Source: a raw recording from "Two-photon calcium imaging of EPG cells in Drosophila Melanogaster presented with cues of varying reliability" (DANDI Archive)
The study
The authors image EPG neurons, the head-direction (compass) cells of the Drosophila central complex, in head-fixed flies walking on an air-supported ball, with a bright stripe and/or wind as direction cues. It asks how cue reliability shapes the head-direction signal and how cues are combined and learned.

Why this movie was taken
One of many recordings across flies and cue blocks. Here wind is the only direction cue, in closed loop (it moves with the fly's own turns), before a block pairing stripe and wind. Adult female, fly 31, 60D05/GCaMP7f; GCaMP7f brightens with calcium. Two-photon view of the protocerebral bridge, which runs across the frame; each half maps the full circle of directions. Top: fluorescence, mean of 12 planes. Bottom: rise above each pixel's 20th percentile in the clip, smoothed; leftover brain movement also shows there. 183 frames, 0 to 59.48 s, about 0.33 s apart, 3 volumes averaged per frame; rotated, possibly mirrored, motion-corrected; scale not recorded. Recorded cumulative heading: within about 30° of start until 24 s, -48° at 25.5 s, -171° at 27 s, -213° at 28.5 s, -332° at 37.5 s, -251° at 51 s, -373° at 58.5 s. The clip had the most turning of three random stretches.

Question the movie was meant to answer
How is EPG activity distributed along the bridge over time, and does it relate to the fly's heading when wind is the only cue?

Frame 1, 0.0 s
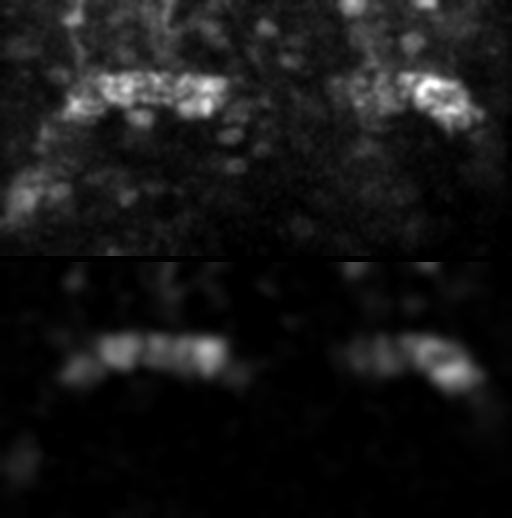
The EPG neurons are the fly's compass. Each takes input in one wedge of the ellipsoid body, a ring-shaped neuropil not in view, and sends an axon to one glomerulus of the protocerebral bridge, shown here. From other work, ring neurons carry visual and wind cues (PMC9477501), turning signals come through PEN neurons (PMC5440168), and local excitation with broad inhibition normally holds activity to one bump on the ring. That bump appears twice in the bridge, once per half, and slides as the fly turns. GCaMP7f reports the calcium that accompanies this firing, though it decays slowly enough to blur fast movement. With wind alone, the question is whether the bump stays compact and follows heading.

At the start, the EPG population is active in one broad zone per half. In one half, calcium is raised across four neighbouring glomeruli, brightest in the most medial of them and again farther out; in the other, it is concentrated toward the outer end and weaker medially. The dimmer stretch between the two bright spots is still well above background, so it is probably a glomerulus that is poorly sampled by the imaged planes, not a gap between rival directions. The two zones sit in matching places, as two copies of one bump should. The dim middle probably holds quieter or poorly sampled glomeruli. The round profiles around the bridge are probably EPG cell bodies. One frame cannot show tracking.

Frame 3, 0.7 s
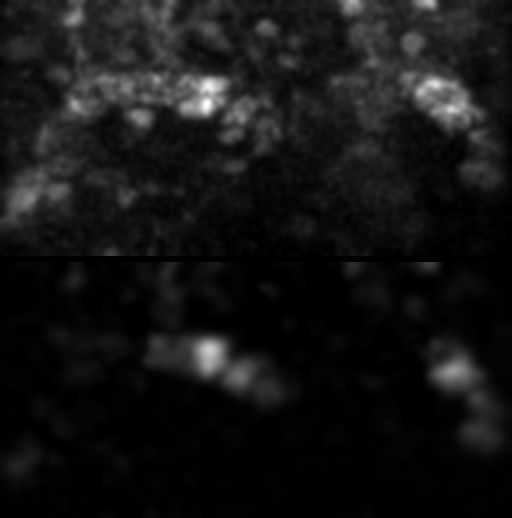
The EPG bump shifts along the bridge by about one glomerulus, in the same direction in both halves. In one half, calcium drains from the outer glomeruli while the brightest one stays put and brightens, and two more medial glomeruli join it. In the other half, the medial glomeruli fade, the outer peak dims only a little, and still more lateral glomeruli light up. Both copies therefore redistribute in the same direction along the bridge, as expected if one bump is shifting around the ring. Cell bodies stay in place, so brain movement is an unlikely cause.

The outer activity at the start was probably the bump's trailing flank, cleared within 0.7 s by inhibition and calcium decay. The newly active medial glomeruli show that part of the dim middle had simply been quiet. Heading is sampled at 0° and then -14° at 1.5 s, so a small turn could give the shift its direction. It is smaller than the roughly 45° one glomerulus represents, so either a brief turn went unsampled or the bump also drifted.

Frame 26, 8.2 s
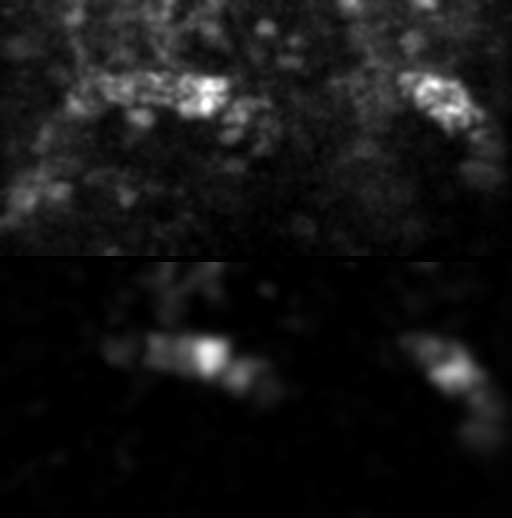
The EPG population is holding one direction while the bump rocks around it. In the first half, the inner glomerulus stays the peak throughout, but from about 2 to 5.9 s calcium returns to its lateral neighbours as the medial ones dim. By 6.9 s this has reversed, and by 8.2 s the lateral side is faintly returning. In the other half, the medial edge strengthens as the outermost glomeruli fade, then the balance reverses too. Such matched shifts in both copies point to one bump moving back and forth, rather than independent flicker or brain movement.

The rocking goes with small recorded turns. Heading reaches +18° and +27° at 3 and 4.5 s, while the lateral side is raised, then returns to +6° at 6 s and -8° at 7.5 s as the bump swings to the medial side. All of this is less than the roughly 45° one glomerulus represents, so turning signals passed on through PEN neurons could tip the balance without moving the peak. The swing near 7 s is larger than the sampled turn, so some noise or unsampled turning is likely.

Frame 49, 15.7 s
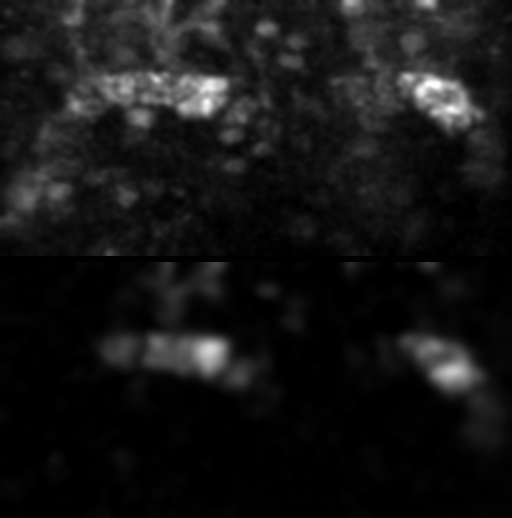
The EPG population keeps holding one direction, still with a rocking bump, and ends slightly displaced toward the lateral side. One fast excursion stands out. By 10.8 s, calcium has moved into the medial glomeruli of the first half and the outermost glomeruli of the other. Only a second later it is back on the opposite flanks, with the first half's lateral glomeruli clearly raised. The whole swing covers about 45°, or one glomerulus. Activity then varies less, and by 15.7 s the first half's peak is dimmer and its lateral flank stronger, while the other half has gained medially and lost part of its outer tail.

This excursion matches a real turn: heading goes from -18° at 10.5 s to +21° at 12 s, nearly the same size, then stays within about 10° as the bump quietens. The peak glomeruli never change, so the turn redistributes activity within one broad bump, with local excitation probably keeping the neighbours partly active. Wind and PEN-carried self-motion both change with such turns, so either could be moving the bump.

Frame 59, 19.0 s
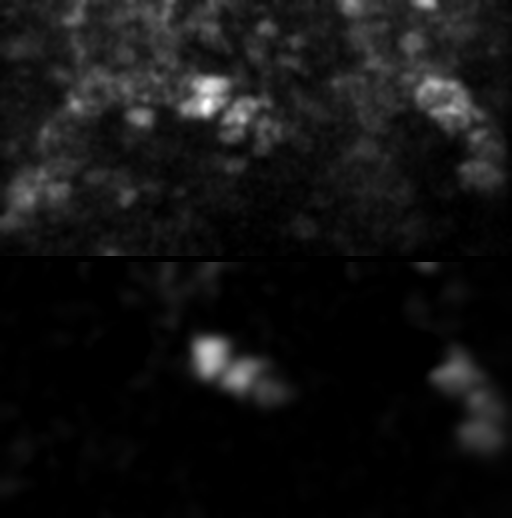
The EPG bump rocks once more, then swings quickly toward the medial glomeruli of the first half and the outermost glomeruli of the other. A weak swing that way by 16.7 s reverses by 17.3 to 18.0 s. Then, within about a second, the first half's lateral flank falls nearly to background while two medial glomeruli brighten beside the persistent peak. Over the same second, the other half loses its medial edge, its former peak dims and its outermost glomeruli light up. Branched processes near the bridge dim along with the lateral flank, so they are probably neurites of those EPG neurons.

The matched change in both copies again points to one bump moving. Heading turns the matching way, from -11° at 18 s to -26° at 19.5 s, so turning input through PEN neurons, with inhibition silencing the trailing side, would explain the direction. The bump ends about where that heading predicts. Its path is longer, roughly 60°, because it starts from a lateral swing at 17.3 to 18.0 s that no sampled heading shows; that part could be a brief unsampled turn or drift.

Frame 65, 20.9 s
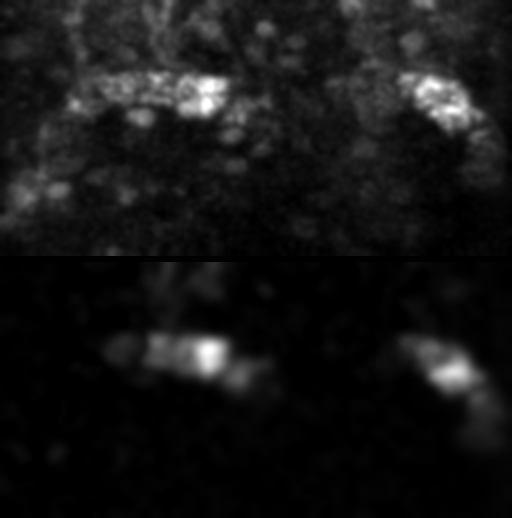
The EPG bump swings back, undoing the displacement at 19.0 s. It stays displaced for about 0.6 s, then moves within roughly a second. In the first half, the persistent peak brightens as its lateral neighbours switch on one after another, while the two medial glomeruli fade. In the other half, the former peak recovers, the medial edge lights up and the outermost glomeruli dim. The leading side rises while the trailing side is still bright; lingering GCaMP7f calcium probably adds to this overlap. The branched processes brighten again with the lateral flank, supporting their identity as neurites of those EPG neurons.

The fly really does turn back here: heading goes from -26° at 19.5 s to +13° at 21 s, about 39°, and the bump's centre moves back by about 40°. This small turn and counter-turn are followed almost degree for degree, so they look like tracking rather than drift. The peaks end brighter mainly because the bump is centred again on glomeruli that show up strongly, so extra drive need not be invoked.

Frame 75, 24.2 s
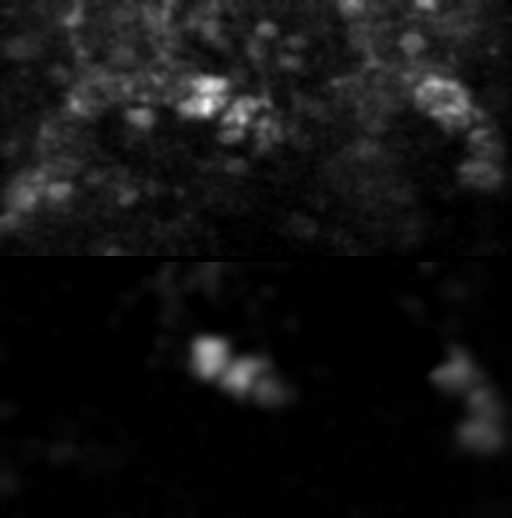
The EPG bump holds its direction for about 2.5 s apart from a small wobble near 22.2 s, then swings toward the medial glomeruli of the first half and the outermost glomeruli of the other. Until 23.2 s the peaks stay put, while the first half's lateral flank weakens unevenly. From 23.5 to 24.2 s the change is fast: that flank falls nearly to background and two medial glomeruli brighten until the nearer one approaches the persistent peak. In the other half, the medial edge disappears, the former peak dims and the outermost glomerulus becomes about as bright. The branched processes fade with the lateral flank, as before.

Heading moves the same way, from +13° at 21 s through -5° at 22.5 s to -23° at 24 s, so turning input through PEN neurons is probably pushing the bump. The bump has not spread; it is slightly narrower than before. Both copies look dimmer probably because the glomeruli it now occupies give less signal in these planes.

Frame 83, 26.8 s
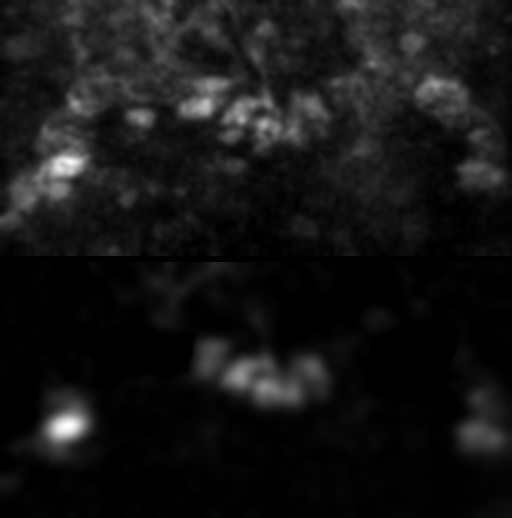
The EPG bump follows a large, fast turn, travelling far enough to wrap around the ends of the compass map. It barely moves until 25.5 s, then shifts fast. In the first half, the long-persistent peak fades as calcium passes to the medial glomeruli, while the outer-end glomerulus switches on from 26.1 s and is the brightest by 26.8 s. In the other half, the former peak falls nearly to background, the outermost glomerulus stays active, and the innermost ones, across the midline, light up. Each half maps a full circle, so its two ends represent neighbouring directions and these apparent jumps are one continuous movement.

Heading runs from -48° at 25.5 s to -171° at 27 s, averaging 82° per second. PEN input likely pushes the bump, and wind may help place it. Yet the bump's centre has moved only about 40 to 50° by 26.8 s, so it is falling behind the fly. Slow GCaMP7f kinetics could add a short delay; a turn too fast for the circuit to integrate fully could leave a lasting one, as a model of this circuit predicts when bump speed saturates (PMC5440168).

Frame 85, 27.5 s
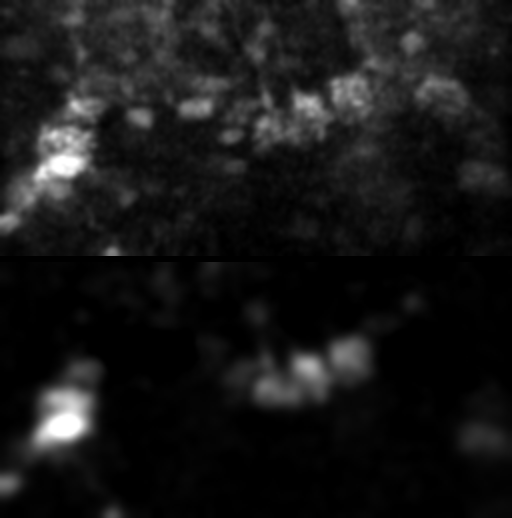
The EPG bump continues around the compass map in the same direction. In the first half, the outer-end glomerulus brightens further, then its inward neighbour joins strongly by 27.1 s and the next one faintly by 27.5 s, while the old inner peak and its medial neighbour fade; only the innermost glomerulus stays active. In the other half, two glomeruli just lateral to the midline light up in turn and the outermost one dims. This matched movement strengthens the wrap-around reading. Small profiles beyond the first half's outer end brighten too, probably cell bodies or neurites of newly recruited EPG neurons.

The direction fits heading passing -171° at 27 s toward -213° at 28.5 s, and the movement is probably driven by PEN input, with inhibition clearing the trailing side. The bump still trails the heading by about one glomerulus or more. Because wind moves with the turn, its contribution cannot be separated from self-motion.

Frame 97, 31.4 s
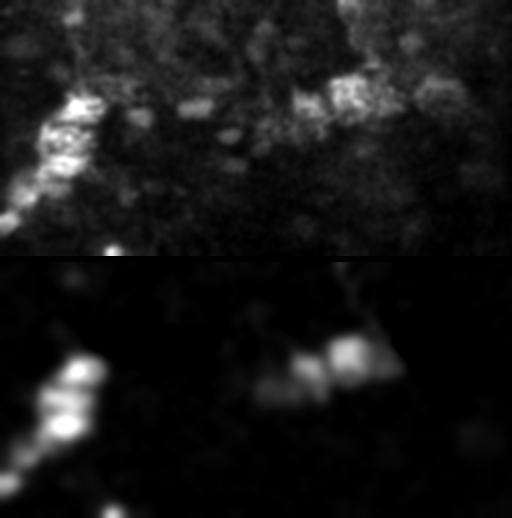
The EPG bump holds its new direction after the turn, then takes another step the same way. From 27.5 to 30.7 s the first half's outer-end glomerulus stays brightest and the other half stays active just lateral to the midline. One brief advance at 28.8 s reverses by 29.4 s in both copies, like the earlier rocking. By 31.4 s, within about 0.7 s, the third glomerulus inward in the first half rises close to the outer end. In the other half, the medial trailing side fades, the lateral peak strengthens and the next glomerulus joins; its sharp edge is probably processing, but the unprocessed fluorescence rises there too.

The pause and step both fit heading, which is nearly constant (-213° at 28.5 s, -219° at 30 s) and then reaches -248° at 31.5 s. But the bump sits about one to one and a half glomeruli behind the position that heading predicts from the start of the clip. Because this gap persists for over three seconds, it is not just slow GCaMP7f; the compass appears to have under-rotated during the fast turn. Profiles beyond the first half's outer end brighten slightly after it, as expected for recruited cell bodies or neurites.

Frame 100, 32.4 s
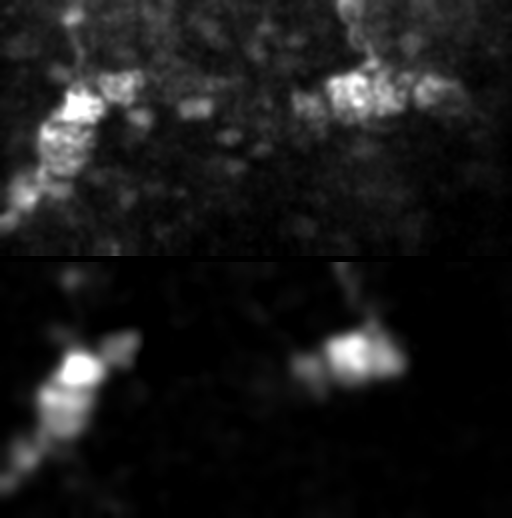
The EPG bump keeps travelling in the direction of the turn, so the step at 31.4 s was not another brief rocking. Over about a second, the first half's outer-end glomerulus dims, the third inward becomes the clear peak, and the fourth switches on. In the other half, the medial trailing side fades while the glomerulus lateral to the peak brightens strongly. The next lateral one brightens too, visible mainly in the unprocessed fluorescence, probably because its long activity early in the clip raised its baseline.

Local excitation probably recruits the leading side while inhibition silences the trailing side, with PEN input setting the direction. The bump covers about one glomerulus, roughly 40°, while heading goes only from -248° at 31.5 s to -264° at 33 s. It is therefore moving faster than the fly and closing part of the gap left by the fast turn, perhaps because a wind cue is correcting the compass, although self-generated drift could do the same. Profiles beyond the first half's outer end dim with that glomerulus, supporting their identity as its EPG cell bodies or neurites.

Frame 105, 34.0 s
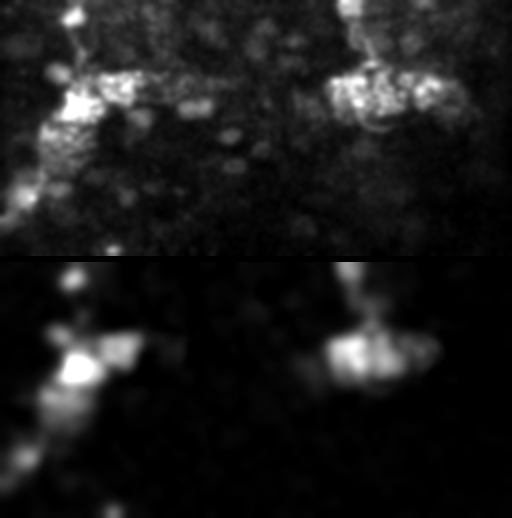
The EPG bump keeps moving the same way, but now creeps instead of stepping: activity shifts from trailing to leading glomeruli over the whole 1.6 s while the peak stays in place. In the first half, the third glomerulus inward remains brightest as the two outer ones fade, the fourth strengthens steadily, and the fifth is just appearing by 34.0 s. In the other half, the medial edge falls nearly to background, the peak dims slightly, and the lateral glomerulus suspected at 32.4 s now clearly rises above its baseline.

The bump's centre has moved by about half a glomerulus, roughly 25°. That fits a slow turn: heading goes from -264° at 33 s to -282° at 34.5 s, about 12° per second. Weak, sustained PEN input could tip the balance this gradually. Processes and small round profiles beside both halves brighten, probably neurites and cell bodies of the newly recruited EPG neurons, whose calcium builds more slowly.

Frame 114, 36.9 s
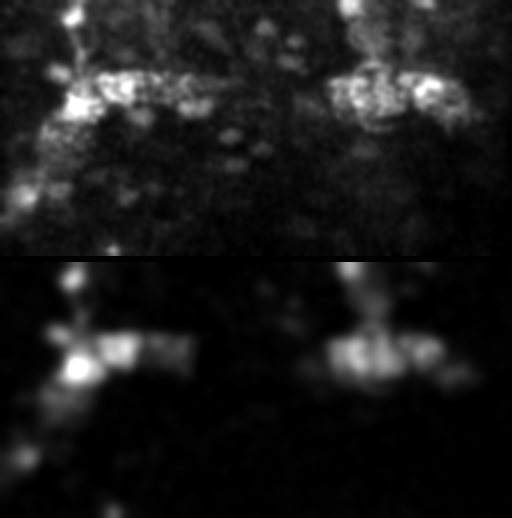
The EPG bump mostly pauses, then advances again toward its original glomeruli. From 34.0 to 35.9 s the balance barely changes; a faint rise in the first half's fifth glomerulus at 35.0 s fades again, a small wobble. Then, within about a second, the two outer glomeruli lose calcium, the third dims but stays the brightest, the fourth brightens slightly, and the broad fifth switches on. In the other half, the medial peak dims, the lateral glomerulus strengthens and the next one out appears; this is the sixth from the midline, where that half's original peak sat. The unprocessed fluorescence now makes the lateral glomeruli relatively brighter, which their raised baseline partly hides.

Both copies gain on the leading side while the trailing side falls, probably as PEN input recruits new EPG neurons before inhibition and calcium decay clear the old ones. Heading changes only from -282° at 34.5 s to -297° at 36 s during the pause, and the advance begins afterwards as the fly turns on. The bump still sits about one glomerulus behind the heading.

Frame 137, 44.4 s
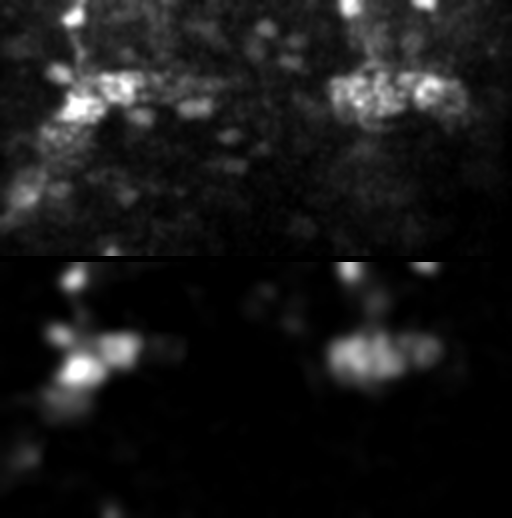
The EPG bump stops advancing and moves back and forth around one direction, following small turns. The leading side recruited by 36.9 s holds until 38.2 s, then by 40.5 s the first half's fifth glomerulus falls to background, the fourth dims and the second brightens, while the other half loses its lateral side and regains its medial edge. Both copies then swing forward by 43.1 s and partly back by 44.4 s. The first half's third glomerulus stays the brightest, so local excitation probably keeps a stable core while PEN-carried turns tip its flanks.

Each phase has its turn. Heading peaks at -332° at 37.5 s, returns to -302° at 40.5 s, goes forward to -328° at 43.5 s and is back to -306° at 45 s, and the bump's centre makes the same excursions of about 30 to 40°. Yet it sits about two glomeruli short of its original position although heading is only 30 to 60° short of a full circle. The bump therefore follows every small turn while keeping a nearly constant lag of about one glomerulus or slightly more, left over from the fast turn.

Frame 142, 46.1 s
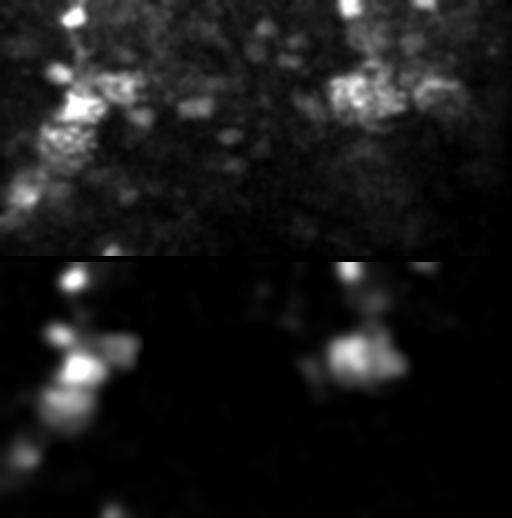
The EPG bump slides backward, away from its original glomeruli and opposite to the large turn, gradually over the whole 1.7 s. In the first half, the faint fifth glomerulus is silent by 45.1 s and the fourth dims steadily, while the second brightens and activity farther out rises slightly. The third remains the peak. In the other half, the lateral glomerulus fades to near its baseline by about 45.4 s as the medial side strengthens and a faint medial edge appears. A small profile above that lateral glomerulus dims too, so it may be a cell body or neurite of those EPG neurons.

The centre moves by about 30°, less than one glomerulus, and the fly is turning back by a similar amount, from -328° at 43.5 s through -306° at 45 s to -294° at 46.5 s. A slow counter-turn carried by PEN input, with wind shifting in step, would explain this without drift. The lag behind the heading stays about what it was.

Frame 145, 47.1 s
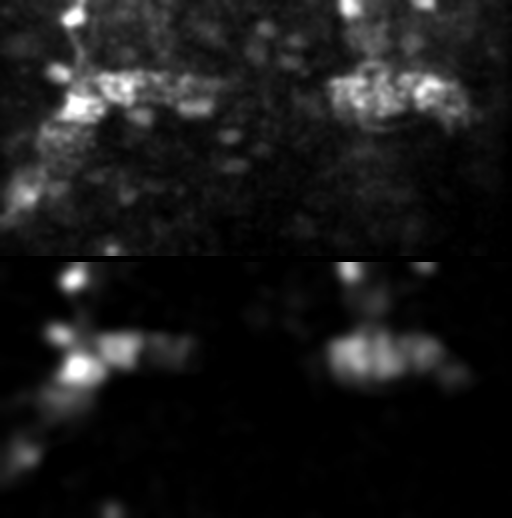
The EPG bump reverses and swings forward again, toward its original glomeruli. The balance starts tipping by 46.4 s and moves clearly by 47.1 s. In the first half, the second glomerulus fades as the fourth brightens and the broad fifth switches back on, while the third stays the peak. In the other half, the medial edge disappears, the medial peak dims, and the lateral glomerulus and the one beyond it, the sixth from the midline, rise again, more strongly in unprocessed fluorescence because of their raised baseline.

Both copies gain on the leading side, much as at 36.9 s, probably through PEN input from a brief turn. The fly does turn forward, from -294° at 46.5 s to -306° at 48 s. The bump moves about 35°, more than that, so the lag behind the heading begins to shrink. An unsampled turn could account for part of the difference; otherwise the compass is correcting itself.

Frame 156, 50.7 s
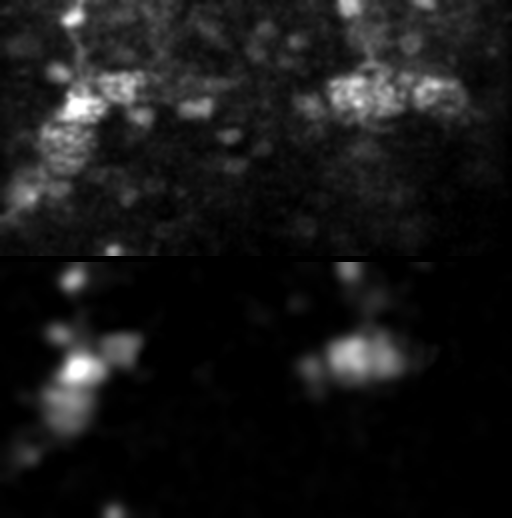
The EPG bump retreats from its original glomeruli, following a real counter-turn. The forward displacement holds from 47.1 to 48.4 s, then reverses quickly by 49.0 s and continues more slowly. In the first half, the fifth glomerulus fades to background and the fourth dims as the second brightens and the outer end begins to rise, while the third stays the peak. In the other half, the lateral glomerulus and the one beyond it fall towards baseline and the medial edge reappears. The small profile above that lateral glomerulus dims too, as at 46.1 s.

Heading goes from -306° at 48 s to -283° at 49.5 s and -251° at 51 s, and the bump's centre moves back by about 35 to 40° up to 50.7 s. PEN input from this counter-turn probably drives the retreat. The bump retreats a little less than the fly turns, so the lag left by the earlier fast turn keeps shrinking instead of growing. Wind input pulling the compass back into register could do this, but the movie cannot show it.

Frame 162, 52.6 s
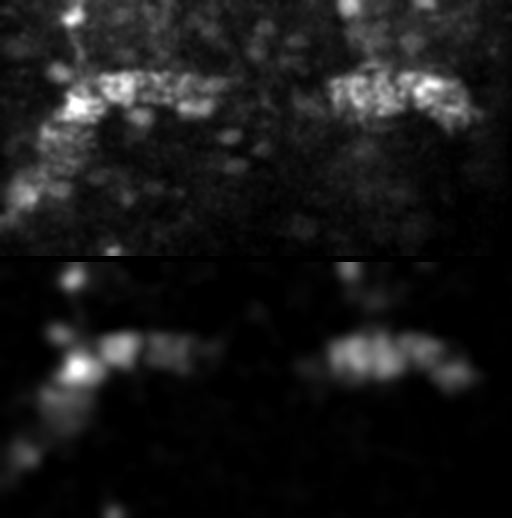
The EPG bump completes its retreat, then swings sharply forward toward its original glomeruli. Until 51.6 s, in the first half, the second glomerulus brightens strongly and the outer-end one is recruited until both match the third, while the fourth fades; in the other half, the medial edge strengthens as the lateral side dims. By 52.0 s, one frame later, both copies reverse by nearly a glomerulus, and the shift continues more slowly to 52.6 s: the outer end and second glomerulus dim, the fourth brightens and the fifth switches on, matched by the fifth and sixth glomeruli of the other half.

The full retreat brings the bump about 65 to 75° back from its farthest point near 37.5 s, close to the 81° that heading turns back by 51 s. The forward swing fits the fly's renewed turn, from -251° at 51 s to -280° at 52.5 s, probably through PEN input, but it is faster and a little larger than the sampled turn. By the end the bump is less than half a glomerulus behind the heading at most weightings, so much of the earlier lag has gone.

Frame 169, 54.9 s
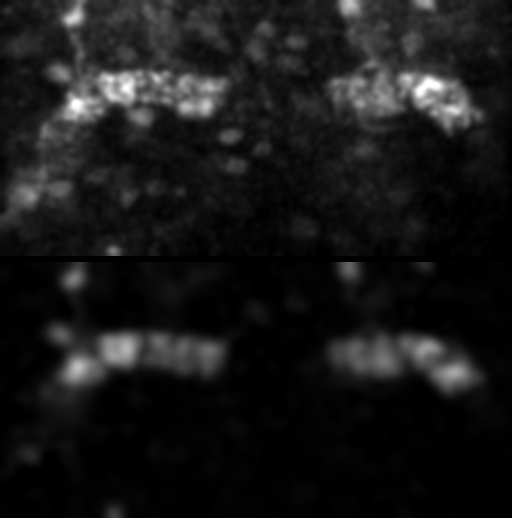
The EPG bump moves forward again, and its peak finally leaves the first half's third glomerulus. After a slight backward wobble at 52.9 s, the second glomerulus fades steadily as the third holds. Then from 54.3 to 54.9 s the third dims sharply, the fourth matches or slightly exceeds it, and the fifth and sixth brighten together; this is the first return of the sixth, the original peak, since the large turn. In the other half, the medial glomeruli lose calcium as the fifth and sixth from the midline rise, until these two are the brightest above baseline.

The trailing side falls as the leading side fills, so inhibition and calcium decay probably clear the old direction while PEN input recruits the new. The activity now spreads over four glomeruli, probably caught mid-shift. Heading changes only from -280° at 52.5 s to -283° at 54 s and -303° at 55.5 s, yet the bump advances about 25 to 30°. It has therefore caught up: its position now matches the heading almost as it did before the large turn, so the lag of about one glomerulus has closed, perhaps through wind input.

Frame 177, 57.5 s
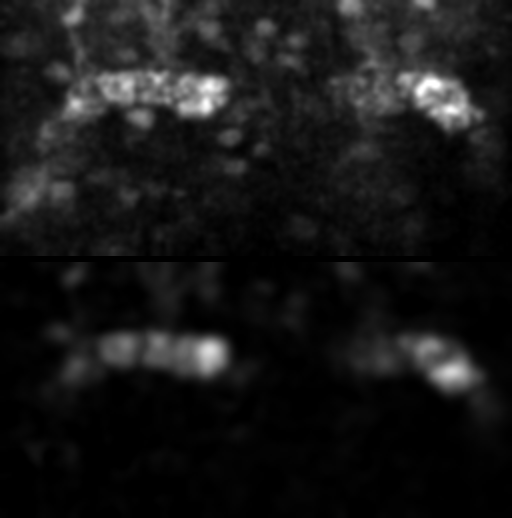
The EPG bump completes its forward move, and the sixth glomerulus of each half, its original peak, takes over. After a very small backward wobble at 55.2 s, the first half's sixth brightens by 55.9 s, holds, then rises again by 57.5 s as the third fades towards background and the fourth dims. Opposite, the medial glomeruli lose calcium until little remains. Profiles beside the third glomerulus dim while processes above the fifth and sixth brighten, probably neurites and cell bodies of EPG neurons leaving and joining the bump.

PEN input from the renewed turn probably drives this, with lingering calcium or broad excitation keeping the fourth and fifth partly active. Heading goes from -303° at 55.5 s to -327° at 57 s and the bump moves about 20 to 30° over the same time, staying within about 20° of the position it predicts. The compass offset is therefore roughly what it was at the start, so the lag after the fast turn was temporary. Wind anchoring and self-motion remain inseparable.

